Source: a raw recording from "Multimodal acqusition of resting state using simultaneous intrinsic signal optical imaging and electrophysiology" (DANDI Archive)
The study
The sensorimotor cortex of two anaesthetised squirrel monkeys was recorded at rest over 35 sessions, with optical imaging and a 32-channel linear electrode array at the same time. The collection was made so that spontaneous blood-related fluctuations can be compared with local neural activity.

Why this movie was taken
It is one session of that set, not chosen for what it shows: adult male monkey CS, 15 years old, array in a somatosensory site, no stimulus. No dye is used; 630 nm light reflected from the cortical surface is followed. Left: a still reference photo of the surface vessels, repeated in every frame. Right: processed reflectance change (dR/R), apparently filtered to slow fluctuations; mid-gray is none, darker usually means more deoxygenated haemoglobin, brighter less. Fixed contrast, -0.043% to +0.043%. Single cells are not resolved. Harsh black-and-white speckle is likely glare, the electrode or noise. The clip runs 0 to 159 s, 160 frames about 1 s apart, each averaging two raw frames (457-776 of 1800, 2 per s), lightly smoothed. No motion correction was added. Scale not recorded; the picture may be rotated or mirrored. The electrode signals are not shown.

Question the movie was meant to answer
Does reflectance of the cortical surface change at rest, and if so, where, how slowly and in what spatial pattern?

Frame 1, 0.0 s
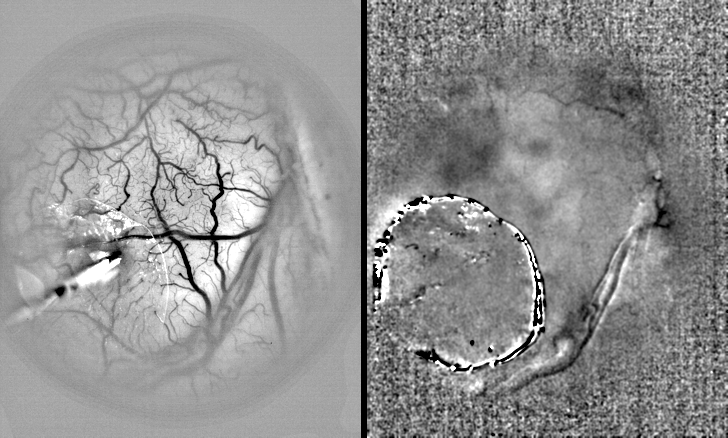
The sensorimotor cortex is at rest under anaesthesia, yet its surface is not uniformly oxygenated relative to baseline. Its neurons fire spontaneously and consume oxygen taken from haemoglobin in the capillaries. Arterioles, adjusted by neurons, astrocytes and their own smooth muscle, set the inflow, and pial veins drain the blood. Deoxyhaemoglobin absorbs 630 nm light more strongly than oxyhaemoglobin, so the darkest branching vessels in the reference photo are probably veins. Other work shows that such blood signals fluctuate over seconds to tens of seconds, partly following local activity and partly through vasomotion. This session asks where and how slowly that happens without a stimulus.

At this moment, two territories are dark, suggesting more deoxyhaemoglobin: a broad patch of cortex beside the electrode region, and the far margin opposite it. The cortex between them is mildly brighter and encloses a small darker spot. These soft-edged domains span many vessel branches, as expected of a signal from the capillary bed. A thin surface vessel at the far margin is also dark along its length, perhaps from deoxygenated blood or greater blood volume. The paired light and dark edges of the large marginal vessel could reflect a diameter change or slight brain movement. The speckled ring around the electrode is probably a glare edge, so I would not read it as physiology. One frame cannot yet show fluctuation.

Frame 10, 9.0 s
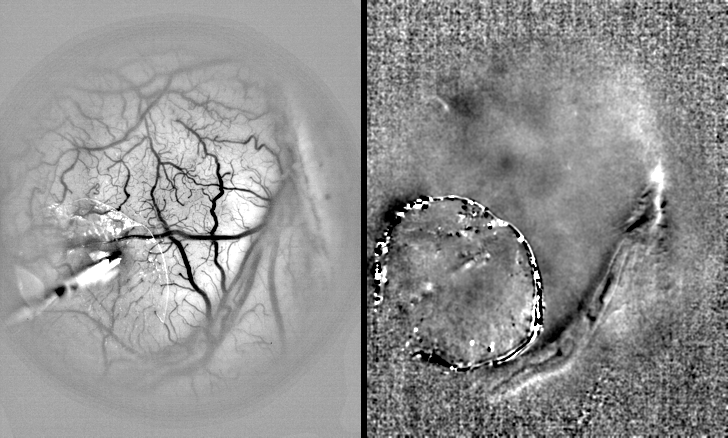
The resting cortex is changing its blood oxygenation within seconds without any stimulus, and different parts are changing in different directions. The broad dark domain above the electrode fades and breaks up, leaving two small dark spots, so deoxyhaemoglobin has probably fallen across most of it. Inflow there may have risen as arterioles relaxed, or local oxygen use may have dropped; reflectance alone cannot separate these.

Toward the far margin, cortex that was dark turns bright, mostly after about 4 s, and the thin dark surface vessel there fades along with it. This pairing suggests that fresher blood reached both tissue and vessel, or that their blood volume fell.

Along the large marginal vessel, the light and dark edges rearrange and partly reverse, while tissue on its electrode side darkens. Fringes that swap sign fit a diameter change or slight brain displacement better than oxygenation alone. The halo beside the electrode also reverses, so movement or glare may contribute, including to the bright spot at the vessel's end.

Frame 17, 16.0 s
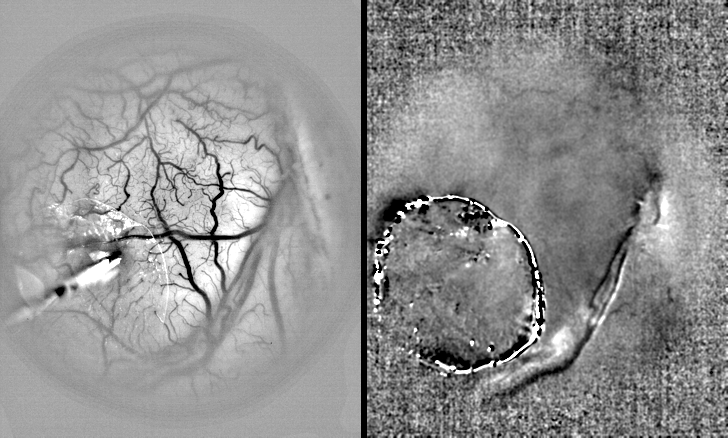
The resting cortex is now reversing its oxygenation pattern. Cortex at the far margin stays bright until about 12 s, then loses that signal and is darker near the end of the large vessel by 16 s, so deoxyhaemoglobin or blood volume there has probably risen again. Having gone from dark to bright and back within about 16 s, this tissue carries a real swing, well above the background outside the brain. Its pace is less secure: even that background cycles only over roughly 11-80 s, so filtering limits which rhythms can appear, and vasomotion is only one candidate.

On the opposite side, the two dark spots dissolve by about 14 s and a broad bright domain replaces the upper one. Brightness seems to pass around the margin toward it, perhaps as a travelling vascular wave, or because neighbouring arteriolar territories cycle out of step. Fine surface vessels, bright near 11 s, give way to faint dark lines by 16 s.

Beyond the marginal vessel, cortex beside the vessel's end brightens strongly by 16 s while cortex farther along darkens, so this cortex holds two territories of opposite sign. The marginal vessel's edge fringes and end spot flip between about 13 and 16 s, again suggesting displacement or diameter change.

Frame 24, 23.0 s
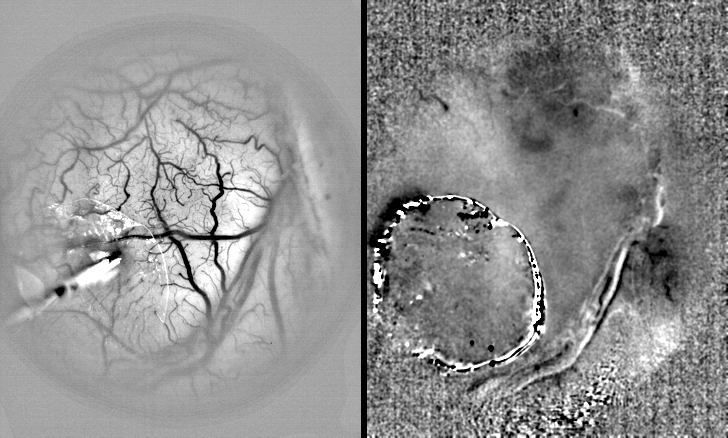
The resting cortex is splitting into smaller territories that cycle out of step. Cortex at the far margin darkens from about 17 s and forms a distinct dark domain by 20-23 s, so deoxyhaemoglobin or blood volume there is probably rising for a second time. The opposite bright domain fades late, while central cortex returns towards baseline.

Surface vessels now separate from the tissue. At the far margin, a thin vessel darkens by 17-18 s, before the domain is fully dark, then segments brighten at 22-23 s while the tissue around them stays dark. This weakens my earlier idea that tissue and vessel change together. An arteriole narrowing and holding less blood could explain it, as could a change in the vessel's oxygenation. A compact dark spot lasting from 18 s may be where a vessel dives into cortex.

Beyond the marginal vessel, a branching vessel turns dark from about 20 s within darker tissue, perhaps draining deoxygenated blood, as nearby tissue brightens. The marginal vessel's fringes reverse again, so displacement remains possible there.

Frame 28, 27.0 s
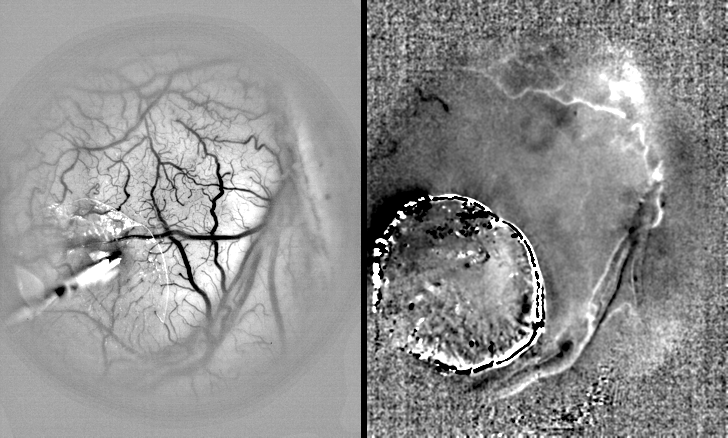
The cortex at the far margin is now recovering from its second dark phase, led by the surface vessel rather than by the tissue as a whole. The thin vessel's bright segments strengthen and join by 25-26 s into one branching line reaching toward the end of the marginal vessel, and tissue beside that end of it brightens strongly. The line is bright along its length without a consistent dark partner, so displacement alone explains it poorly. Constriction of an arteriole, perhaps conducted along its wall, would leave less absorbing blood in it; a vein filling with fresher blood is also possible, and fits the brightening tissue beside it.

The dark domain fades more slowly, shrinking to a weak ring and patch, so deoxyhaemoglobin or blood volume there is probably falling. The compact spot nearly vanishes too; if a vessel dives there, its signal is transient.

Beyond the marginal vessel, the dark branching vessel and surrounding tissue fade by 26-27 s. The opposite domain moves the other way: it loses its brightness and falls below baseline by 27 s, and a short surface vessel there, dark since about 21 s, remains dark. Deoxyhaemoglobin or blood volume is therefore probably rising there as the margin recovers, and territories remain out of step.

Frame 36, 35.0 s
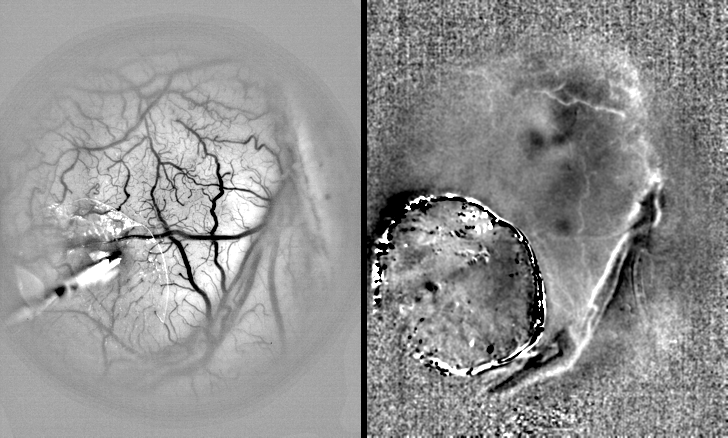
The resting cortex has begun another deoxygenation phase, now centred between the far margin and the electrode. From about 31 s, the remnant of the earlier ring and patch deepens into focal dark spots; by 34-35 s they have joined, and a broad domain with another spot has darkened between them and the electrode. Deoxyhaemoglobin or blood volume is probably rising there, starting in small territories. Their reappearance near the old remnant suggests a local vascular unit, perhaps around a penetrating vessel.

Thin bright lines appear at 31-32 s, before most of this darkening, and follow large dark vessels in the reference photo. If these are veins, they may be receiving fresher blood or holding less blood while the tissue deoxygenates; slight displacement could also brighten one edge.

At the far margin, the bright tissue fades from about 31 s, but the thin vessel keeps its brightness until about 34 s and is still visible at 35 s. Its proposed constriction or fresh-blood phase thus outlasts the tissue's recovery. Cortex on the opposite side, dark at 30 s, returns to about baseline, so territories remain out of step.

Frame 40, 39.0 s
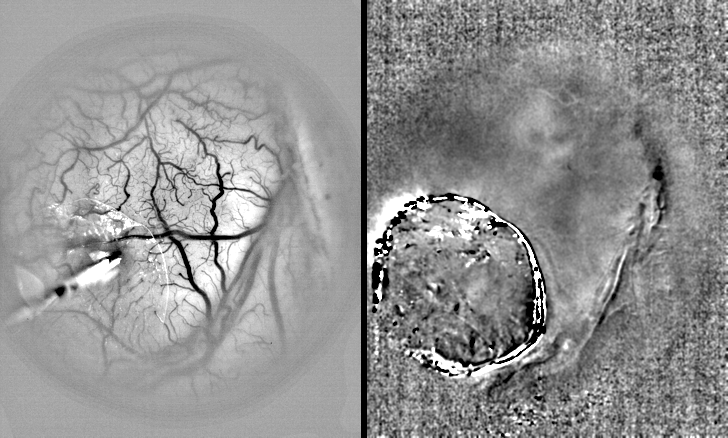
The deoxygenation phase between the far margin and the electrode is ending, after about 8 s. The focal dark spots and the broad domain fade together, mostly after 37 s, so deoxyhaemoglobin or blood volume is probably falling as inflow recovers or oxygen use drops. Around the upper spot, the tissue becomes bright while the spot lingers as a faint darker core. If a vein emerges there, it could still be draining older blood while the capillary bed is already refreshed.

The bright lines along the veins and the far-margin branch fade over the same seconds, so this vascular phase seems to end across both vessels and tissue. Cortex on the opposite side, slightly bright before, darkens from about 37 s, again out of step.

The marginal vessel's bright edge weakens and its end turns from bright to dark at 36-38 s, just as the electrode halo flips the other way. That shared timing favours slight brain movement or glare over local oxygenation there.

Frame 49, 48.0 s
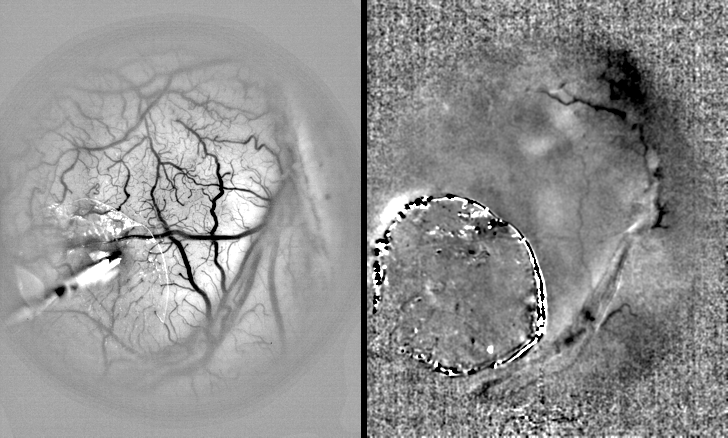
The resting cortex is entering a third dark phase at the far margin, about 25 s after the second, so this territory fluctuates repeatedly though not strictly regularly. Its thin surface vessel, still bright until about 37 s, has reversed sign: darkness appears near the margin by about 42 s, then extends inward by 44-48 s, while marginal tissue darkens more slowly. An arteriole relaxing and filling with blood could produce this, with dilation perhaps conducted along its wall; a vein carrying more deoxygenated blood is the alternative.

Central tissue meanwhile brightens, most strongly around 44-46 s, then shrinks to small patches. Increased inflow could have washed deoxyhaemoglobin out there, but the dark marginal tissue shows that one vessel does not set oxygenation everywhere. Faint dark lines also replace bright ones along central veins, so these veins reverse together with the thin vessel.

The opposite side darkens until about 45 s, then recovers. Beyond the marginal vessel, tissue and a branching vessel darken again alongside the far margin, as at 20-23 s, suggesting that these two territories sometimes share a vascular drive.

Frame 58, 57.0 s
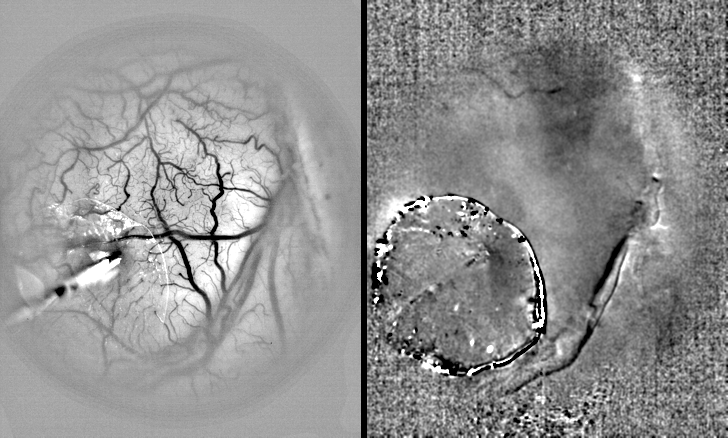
The third dark phase at the far margin peaks at about 50-52 s and then appears to travel inward across the cortex. By 56-57 s marginal tissue has turned bright, while a weaker dark domain lies farther in. Deoxyhaemoglobin or blood volume is therefore probably falling at the margin while still raised in the neighbouring territory.

The thin surface vessel follows the same direction: its darkness reaches finer inward branches by 52-54 s, then clears from the marginal end first, leaving only an inner remnant. If it is an arteriole, dilation may have spread along its wall and relaxed in the same order, with the extra inflow later refreshing marginal tissue. A passing slug of deoxygenated blood or filter overshoot could look similar.

A focal dark spot beside a bright one at 50-54 s merges into the inward domain, and cortex nearer the electrode brightens. Beyond the marginal vessel, the dark branch fades, but the tissue farther along is darkest only at about 55 s and stays dark at 57 s, so it lags the margin rather than following it directly. The marginal vessel's edge darkens sharply without a matching halo reversal, so local displacement or diameter change seems likelier than glare.

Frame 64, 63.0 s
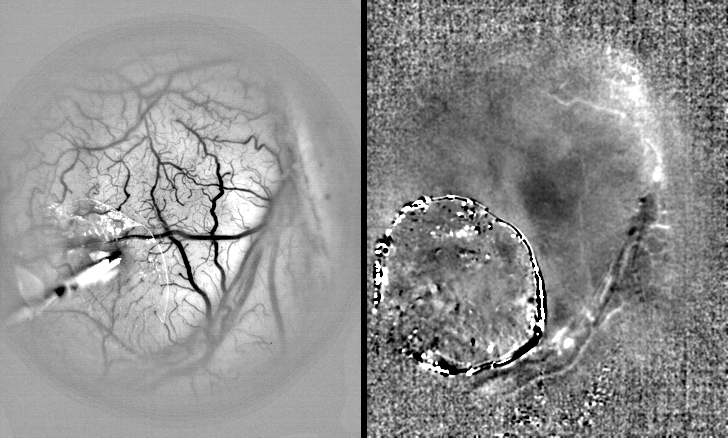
The inward wave of raised deoxyhaemoglobin or blood volume now reaches central cortex. It advances partly in steps: the domain nearer the margin fades over 57-60 s, while a new one emerges from about 60 s and mostly deepens in place. This suggests neighbouring vascular territories recruited in sequence rather than one patch of blood sliding along. The new domain lies between two large veins and ends near one of them, which carries a faint bright line, so it may be a local supply or drainage unit.

Behind it, marginal cortex brightens strongly by 59-60 s. The thin vessel loses its dark inner remnant and turns bright from the marginal side inward over 60-63 s, repeating the direction of its earlier darkening. In the reference photo its course matches a line far paler than the central veins, and it appears to pass across a darker vessel. Both features mildly favour an arteriole, probably constricting as its dilation ends. Yet the vein beside the central domain brightens with it, so fresher or less blood in a vein remains possible.

Beyond the marginal vessel, fine branches also brighten as its dark edge weakens, consistent with shared drive, although displacement may contribute there.

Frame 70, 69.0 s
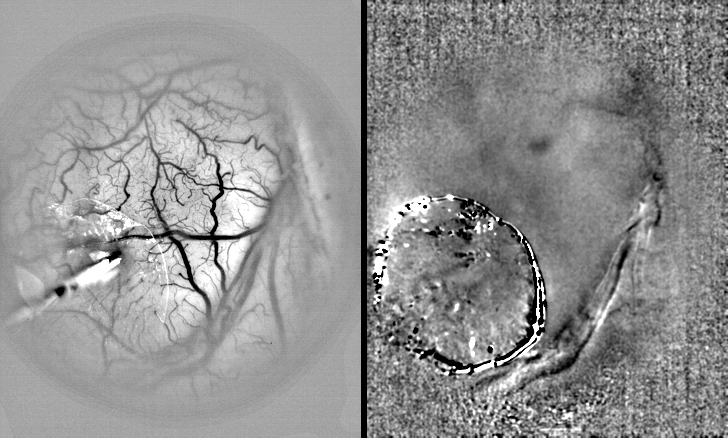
The inward wave ends in central cortex while the far margin starts a fourth dark phase. The central domain stays dark until about 65 s, then fades largely in place by 69 s, so its deoxyhaemoglobin or blood volume is probably falling. Cortex on the opposite side dips mildly at about 63-67 s, less than half as deeply and almost together with the centre, so a further inward step is weak at best. The faint bright line along the vein fades over the same seconds. A compact spot between centre and margin emerges at 66 s and sharpens as surrounding tissue clears, suggesting local drainage near a penetrating vessel.

Marginal tissue and its thin vessel lose brightness from about 65 s; the vessel turns dark at 68-69 s, first near the margin. That repeats the earlier inward order and fits renewed arteriolar filling, although its bright lower border leaves room for displacement. The vessel began darkening near 15, 40 and now 68 s. This is slower than the vasomotion near 0.1 Hz described in anaesthetised rats [PMC12715225], so slow vasomotion is a guess, and filtering may sharpen the rhythm.

Beyond the marginal vessel, tissue begins to lose brightness but is not yet dark, while that vessel's reversing fringes remain ambiguous.

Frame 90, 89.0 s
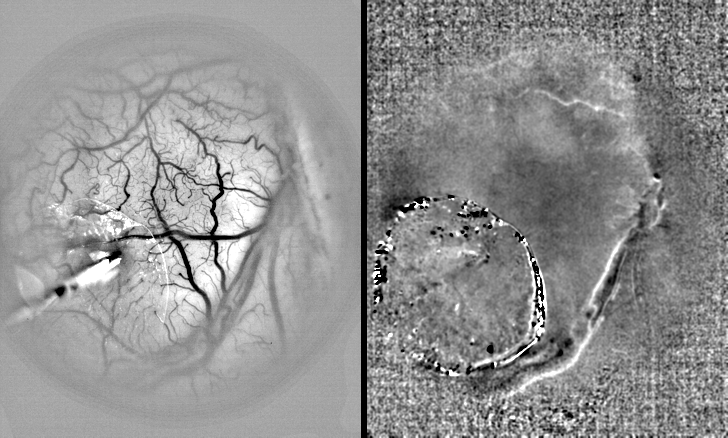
The resting cortex repeats the margin-to-centre order, so that recruitment was not a single event, but this time it is not one moving front. At 72 s the thin vessel and far margin are strongly dark while central tissue is bright. By 76 s darkness has reached two focal spots farther in, close to the earlier compact spot. The spots dissolve into a weak, broad domain at 79-82 s as the margin clears. That domain deepens at 83-86 s in two lobes, one just inside the thin vessel and one in central cortex, while the former spot region turns bright; by 89 s only the central lobe remains strong. Raised deoxyhaemoglobin or blood volume thus appears centrally roughly 15 s after the margin, in steps, probably through neighbouring arteriolar territories recruited in sequence.

The thin vessel leads: its darkness is gone by 82 s, and it brightens from 84 s into a continuous line by 89 s, about 26 s after its last bright phase. Its brightness begins while tissue beside it is still dark. This fits an arteriole filling and then constricting, although filtering may regularise the rhythm.

Tissue beyond the marginal vessel darkens with the margin and fades by 76-79 s. The marginal vessel's edge reverses before the halo does, so shared glare explains it poorly.

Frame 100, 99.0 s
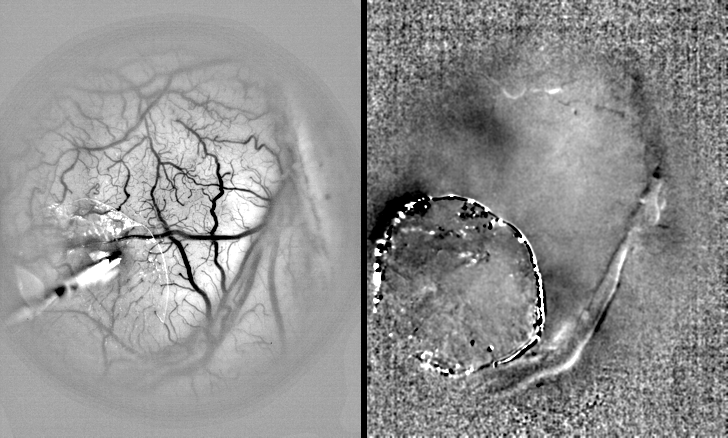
The resting cortex is passing its recovery inward. Until about 92 s the thin vessel and fine branches at the far margin are bright while central cortex stays dark; the central domain then fades, and brightness spreads from tissue near the thin vessel to fill the centre by 97-99 s. Deoxyhaemoglobin or blood volume is therefore probably falling in the same margin-to-centre order in which it rose.

The vessel follows suit: its marginal stretch loses brightness by 97 s and is a thin dark line by 99 s, while inner segments stay bright. An arteriole refilling first at its marginal end would explain this, and a fifth dark phase may be starting, about 30 s after the fourth.

On the opposite side, a dark domain emerges from about 96 s and deepens largely in place. It is stronger and later relative to the centre than the mild dip at 63-67 s, so it could be the wave's next territory or an independent cycle. The marginal vessel's end darkens as the halo also changes, so displacement or glare remains possible.

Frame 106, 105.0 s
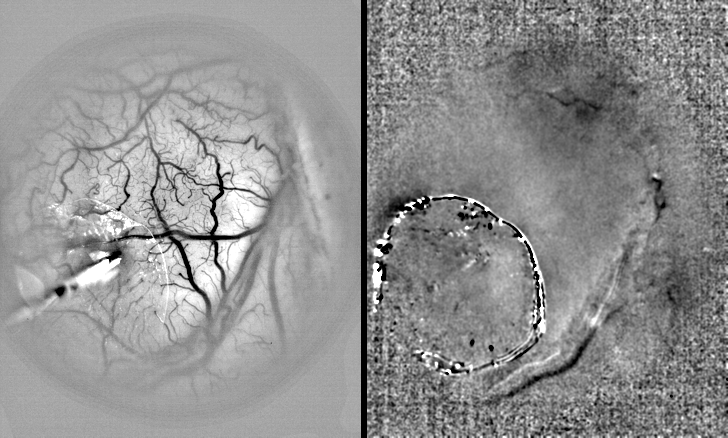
The far margin now enters its fifth dark phase, again led by its thin vessel. The marginal branch, already dark at 99 s, darkens further while surrounding tissue is still bright; the inner segments lose their brightness in turn, the last by about 105 s. Tissue follows from about 103 s, most strongly in a compact spot touching the vessel. An arteriole refilling from its marginal end, then raised blood volume or deoxyhaemoglobin in the tissue it supplies, would give this order; a draining vein could produce a similar spot.

The dark domain on the opposite side fades largely in place by 103 s, and that cortex is slightly bright by 105 s as central brightness retreats toward the electrode. Recovery there after the centre fits its being the wave's next territory, though an independent cycle remains possible.

Beyond the marginal vessel only a small patch darkens, so shared drive is weakly supported this time. The vessel's edge reverses sign, still ambiguous between displacement and diameter change.

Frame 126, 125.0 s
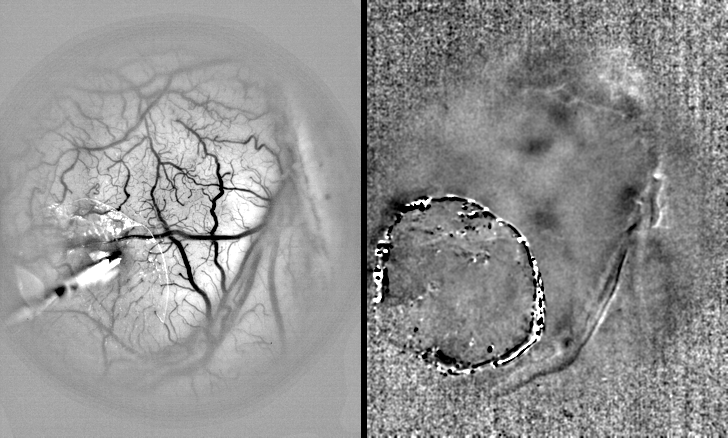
The resting cortex completes its fifth margin-led phase, then deoxygenates in scattered spots rather than repeating a clear inward wave. By 108 s darkness in the thin vessel has reached its inner branches while its marginal stretch has already cleared; the inner branches stay dark until about 119-122 s, again as if an arteriole filled and then constricted in that order. Cortex beyond the marginal vessel, with its fine branches, darkens strongly at 108 s and brightens by 115 s, so shared drive was delayed, not weak as I judged at 105 s.

From 118 s a marginal patch darkens anew, and by 122 s separate spots appear there, in central cortex and beside the marginal vessel's end. They look nearly simultaneous and persist at 125 s, suggesting local raised deoxyhaemoglobin or blood volume, perhaps around penetrating vessels. The marginal stretch of the thin vessel does not darken with them, so this phase is not vessel-led, and its early return breaks the roughly 26-30 s rhythm.

By 124-125 s the outermost marginal tissue is already brightening, and the thin vessel is bright amid partly dark tissue, as at 22-23 s, so vessel and tissue can uncouple. The marginal vessel's edges and halo both change, leaving displacement possible.

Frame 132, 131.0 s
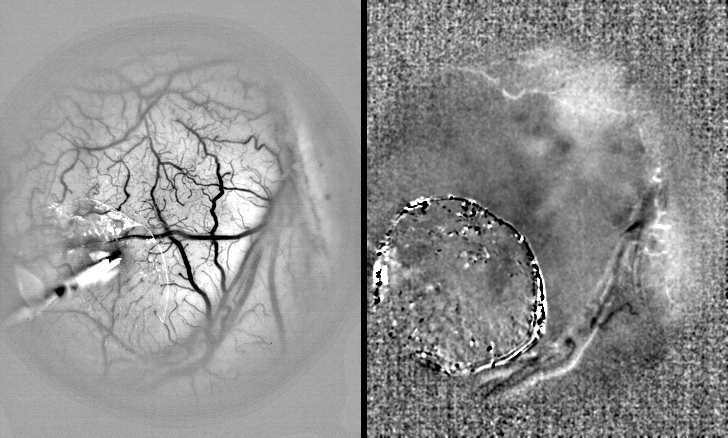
The far-margin cortex is entering a strong recovery phase in which vessel and tissue brighten almost together. A patch of outer marginal tissue is already bright at 125 s; the thin vessel's bright segments join and extend inward by 127-128 s, and the brightness then spreads through the surrounding tissue into a broad domain by 130-131 s. An arteriole constricting along its wall, after its dilation had brought in fresh blood, could contribute, but the early tissue patch means that the vessel does not lead everywhere; falling tissue blood volume is an alternative. By 131 s the marginal stretch stands out less while the inner bend stays bright, perhaps only because the tissue has caught up.

The scattered spots are short-lived: most fade by 128 s, while those nearest the electrode persist and blur into darkening cortex that extends to the opposite side. Deoxyhaemoglobin or blood volume is probably rising there as the margin recovers.

Beyond the marginal vessel, tissue near its end brightens while a branching vessel and tissue farther along darken, so this cortex is not one unit, refining my shared-drive idea. The marginal vessel's edges and halo change together around 128 s, favouring displacement there.

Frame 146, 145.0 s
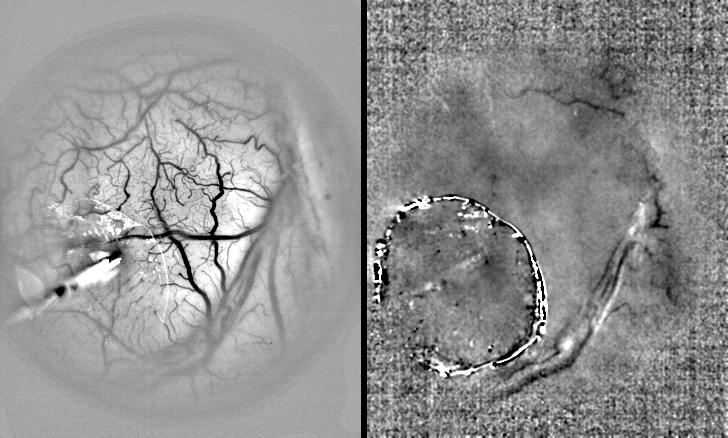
The cortex passes deoxygenation into its centre, then its surface vessels begin a new filling phase. Marginal brightness shrinks from about 136 s while central tissue darkens through 140 s, so deoxyhaemoglobin or blood volume is probably rising there. Thin bright lines again trace the central veins over 136-140 s and fade by 143 s as the tissue clears, repeating the vein-tissue uncoupling seen near 31-35 s. The remaining darkness lies toward the opposite side, consistent with inward recruitment.

The far-margin thin vessel changes from bright to a short dark segment by 143 s, then a dark line reaching inward by 145 s. Branches beside the marginal vessel's end, bright until 140 s, are dark by 145 s. This nearly common reversal suggests arterioles relaxing and filling under a shared drive, with more deoxygenated venous blood as the alternative. About 44 s have passed since the thin vessel last began darkening, further weakening the 26-30 s rhythm. The marginal vessel's edges and halo also reverse, so displacement may contribute near that end.

